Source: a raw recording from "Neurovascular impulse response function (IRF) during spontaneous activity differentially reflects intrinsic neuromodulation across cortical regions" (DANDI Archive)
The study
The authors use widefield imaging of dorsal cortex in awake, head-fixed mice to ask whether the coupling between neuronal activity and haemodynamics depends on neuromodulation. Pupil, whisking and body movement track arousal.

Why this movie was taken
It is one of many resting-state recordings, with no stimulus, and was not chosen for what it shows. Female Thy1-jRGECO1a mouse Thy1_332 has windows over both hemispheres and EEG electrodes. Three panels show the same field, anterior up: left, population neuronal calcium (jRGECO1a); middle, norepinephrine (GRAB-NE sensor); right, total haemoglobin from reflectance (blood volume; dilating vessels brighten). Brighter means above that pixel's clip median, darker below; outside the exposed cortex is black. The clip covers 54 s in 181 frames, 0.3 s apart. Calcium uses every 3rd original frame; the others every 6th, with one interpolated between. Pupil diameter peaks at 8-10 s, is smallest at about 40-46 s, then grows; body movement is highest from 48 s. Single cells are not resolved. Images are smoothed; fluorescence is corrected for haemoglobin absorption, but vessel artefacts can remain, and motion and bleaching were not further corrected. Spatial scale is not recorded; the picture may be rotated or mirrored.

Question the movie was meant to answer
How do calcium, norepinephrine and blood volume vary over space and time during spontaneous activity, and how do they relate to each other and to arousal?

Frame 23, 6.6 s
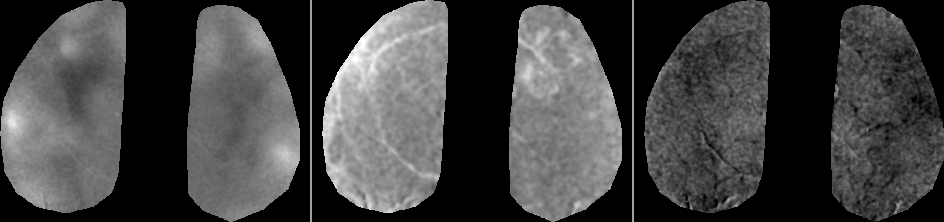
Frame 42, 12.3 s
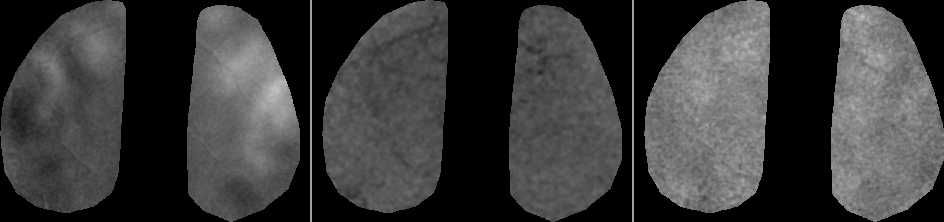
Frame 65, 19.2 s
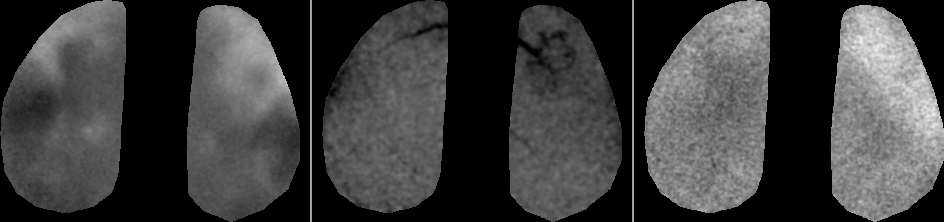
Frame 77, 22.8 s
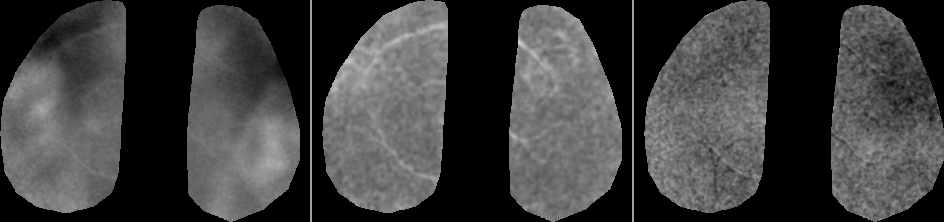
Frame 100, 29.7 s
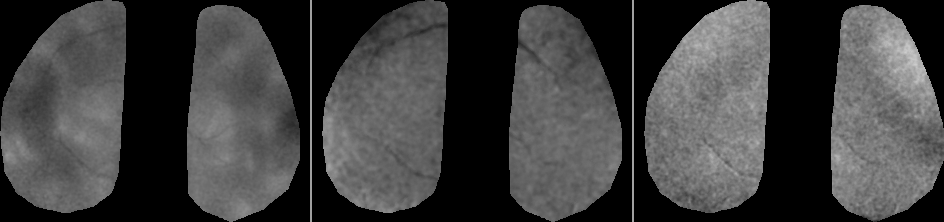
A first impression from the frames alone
A compact, fixed anterior cortical module that switches on and off as a unit. Seen: in one hemisphere the same small anterior focus of jRGECO1a brightens at about 6.6, 15.3, 19.8, 21.6, 26.1, 29.1, 35.4, 39.0 and 43.2 s. At 32.4 s the same site is a discrete dark spot. A matching small focus in the other hemisphere appears at 19.8, 26.1, 35.4 and 43.2 s, and alone at 54.0 s. It is much smaller than the lateral patches and often stands out when nearby anterolateral cortex is quiet. The notes describe only broad anterolateral activity. Inference: a discrete frontal or sensorimotor module (orofacial, forelimb or whisker-motor) has its own drive, usually shared across the callosum. The dark spot at 32.4 s argues against a simple bright expression spot that follows the surrounding level.

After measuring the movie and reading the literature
Small paired front-cortex spots with partly own activity
In three resting recordings of one mouse, a small fixed spot near the front outer edge of each brain hemisphere brightens and dims partly independently of the tissue around it and in step with its mirror spot; this fits a small body-part area of a kind already known.

What cannot be said comes first. Without scale, atlas landmarks, raw fluorescence or face video, neither the body part nor the source of drive can be tested. Several attractive extras failed their controls.

The spot itself is real. In the calcium panel, the two places that vary most against their surroundings are one per hemisphere near the anterolateral border. Choosing the hottest pixel from the first half of the clip lands exactly on each, and it remains the top or nearly the top place in the second half. Contrast with the surrounding ring exceeds that of all 400 random sites, although one random site had as many events. The left spot is brighter than its ring at all nine of the reader's bright times and darker at 32.4 s.

It is a pair. After each side's surround is regressed out, left and right correlate at 0.79, against at most 0.19 with shifted time. Several listed one-sided events are two-sided. Such pairing is good but not exceptional: 14 of 471 left sites do as well.

'On and off as a unit' is too strong. Some 80-85% of the variance is shared with surrounding cortex, and the spot lies in a broad bilateral anterolateral domain. What is local is a graded residue.

Local neuronal activity is the likeliest source. Blood volume at the site rises about 0.9 s later in six of six site-clips of this mouse, as it does in ordinary cortex; in one of the six the map's strongest point lay far away. A pure gain spot is argued against by dark moments with a bright surround in two of three clips; the third had too few to test. Zero-lag correlation with the GRAB channel is unexplained. Excerpting and smoothing could not fix the spot in place, but haemoglobin correction could add to it.

The pair recurs in three of three clips of this mouse. Other mice do not clearly confirm it: in one, a similar pair exists but is not picked out independently; in the other, it is weak. I therefore claim it for one mouse.

Two bolder readings fell. A neighbouring pair seemed to oppose the first, but only one of six comparisons beat random pairs. A preference for quiet periods is shared by random sites.

The best reading is a small body-part subfield, perhaps orofacial by position. Callosal or thalamic sharing is untested. Resting jRGECO1a activity is already known to delineate 92 symmetric parcels, including mouth and forepaw (PMC10592480). The source abstract does not mention the focus; the full paper was not available.

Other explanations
1. Expression or gain hotspot scaling its surround (about 7% as the whole story). For: slope on the ring 1.13-1.17; raw fluorescence unavailable. Against: residual SD is nearly the raw contrast SD (1.47 vs 1.56). Bright with the ring at or below its median: 7 of 36 (left), 9 of 43 (right). Dark with the ring at or above its median: 8 of 16 and 6 of 6 (main), 10 of 18 and 6 of 9 (rec_16137865), but 0 of 0 and 0 of 2 in rec_16137886, where the sign-reversal test has no support. The reader's dark spot at 32.4 s is weaker evidence than claimed, since the left ring was itself 1.6 below its median; a residual of -1.8 remains.

2. Vessel or haemoglobin-correction artefact (about 7%). Against: haemoglobin is delayed (zero-lag r 0.03-0.22 in this mouse) and the haemoglobin panel has no variance focus there. For: local GRAB correlates with calcium at zero lag, r 0.11-0.44 in this mouse and 0.40-0.48 in the second, and negatively (-0.29, -0.37) at 0.9 s on the left in two clips, so crosstalk, correction error or real NE remains unexplained.

3. Motion (about 2%). Against: round focus, about 1-px spread, no increase in variability with movement.

4. Display or processing. Smoothing of 0.8-1.5 px is far below the 8-px half-width. Clip-median subtraction sets zero, so 'dark' is relative, but cannot create a fixed local residual. Every 3rd calcium frame is kept, so timing finer than 0.3 s is lost. Every second haemoglobin and GRAB frame is interpolated, which smooths lags; shift tests keep this smoothness. Haemoglobin correction is the one step that could contribute (rival 2). A 54-s excerpt of 10 min could exaggerate how often the focus appears; three excerpts agree on place.

5. Part of the broad anterolateral frontal domain. Largely true: global-regressed seed maps include the whole anterolateral rim. Only the residual is local.

6. Random peak picking. Against: first-half selection predicts the second half, and the vector to the lateral left focus repeats as (-17,-9), (-15,-9), (-16,-9) px.

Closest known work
NEAREST: PMC10592480 (Cell Reports, opened in part). Same: awake Thy1-jRGECO1a widefield; resting activity delineates 92 bilaterally symmetric parcels consistent in five mice, including mouth and forepaw and finer frontal segmentation; neural events are followed by HbT rises; the anterior lateral frontal cortex is more symmetric at rest. LEFT AS NEW: at most the surround-subtracted behaviour of one small focus pair in one mouse; its figures were not viewed, and a parcel there may be this very site.

PMC5328594 (eLife 2017, opened in part): mouth and nose subfields of S1; spike-linked homotopic maps; cites Mohajerani 2013 for axon-defined motifs. No such focus in the passages read.

PMC5648115 (PLoS One 2017, opened in part): homotopic calcium connectivity, more focal awake; larger seed networks.

PMC8285666 (Neuron 2021, opened in part): tongue/jaw cortex (tjM1 AP 2.0, lateral 2.0 mm) acts separately from whisker cortex in a task; a lead for identity only.

PMC3290658 (rat S1 maps, opened in part): did not settle identity.

PMC5206542 and PMC3928052 could not be opened.

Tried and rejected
1. Anticorrelated neighbouring modules: not unusual against random pairs (1 of 6). Dropped.
2. 'Preferentially during quiet': all 18 correlations of variability with pupil, whisking and movement are negative (-0.12 to -0.70), but random sites also show this (movement median about -0.2). In the main clip it is ordinary (-0.21, -0.07); of six site-clips only rec_16137865 left (-0.72) is below the random 5%, and variability drifts with time in the other two clips. Dropped.
3. Uniquely strong mirror coupling: 14/471, 41/465 and 11/496 left grid sites in this mouse, and 25/471 in the second, match or beat it; some may lie on the focus itself. Narrowed.
4. Special blood-volume echo: no, random sites reach 0.47.
5. Repeat in a second mouse: weak, since first-half selection misses it and stronger foci lie nearby on the left. Narrowed to one mouse.
6. First haemoglobin and GRAB test used panel offsets 10 px wrong; replaced by offsets 322 and 644 with zero mask mismatch.
7. Lateral pair's haemoglobin echo: above the circular-shift 95% in 4 of 6 site-clips, with the hemisphere map peak elsewhere in all six.
8. Not possible: atlas registration, raw fluorescence, face or limb video.

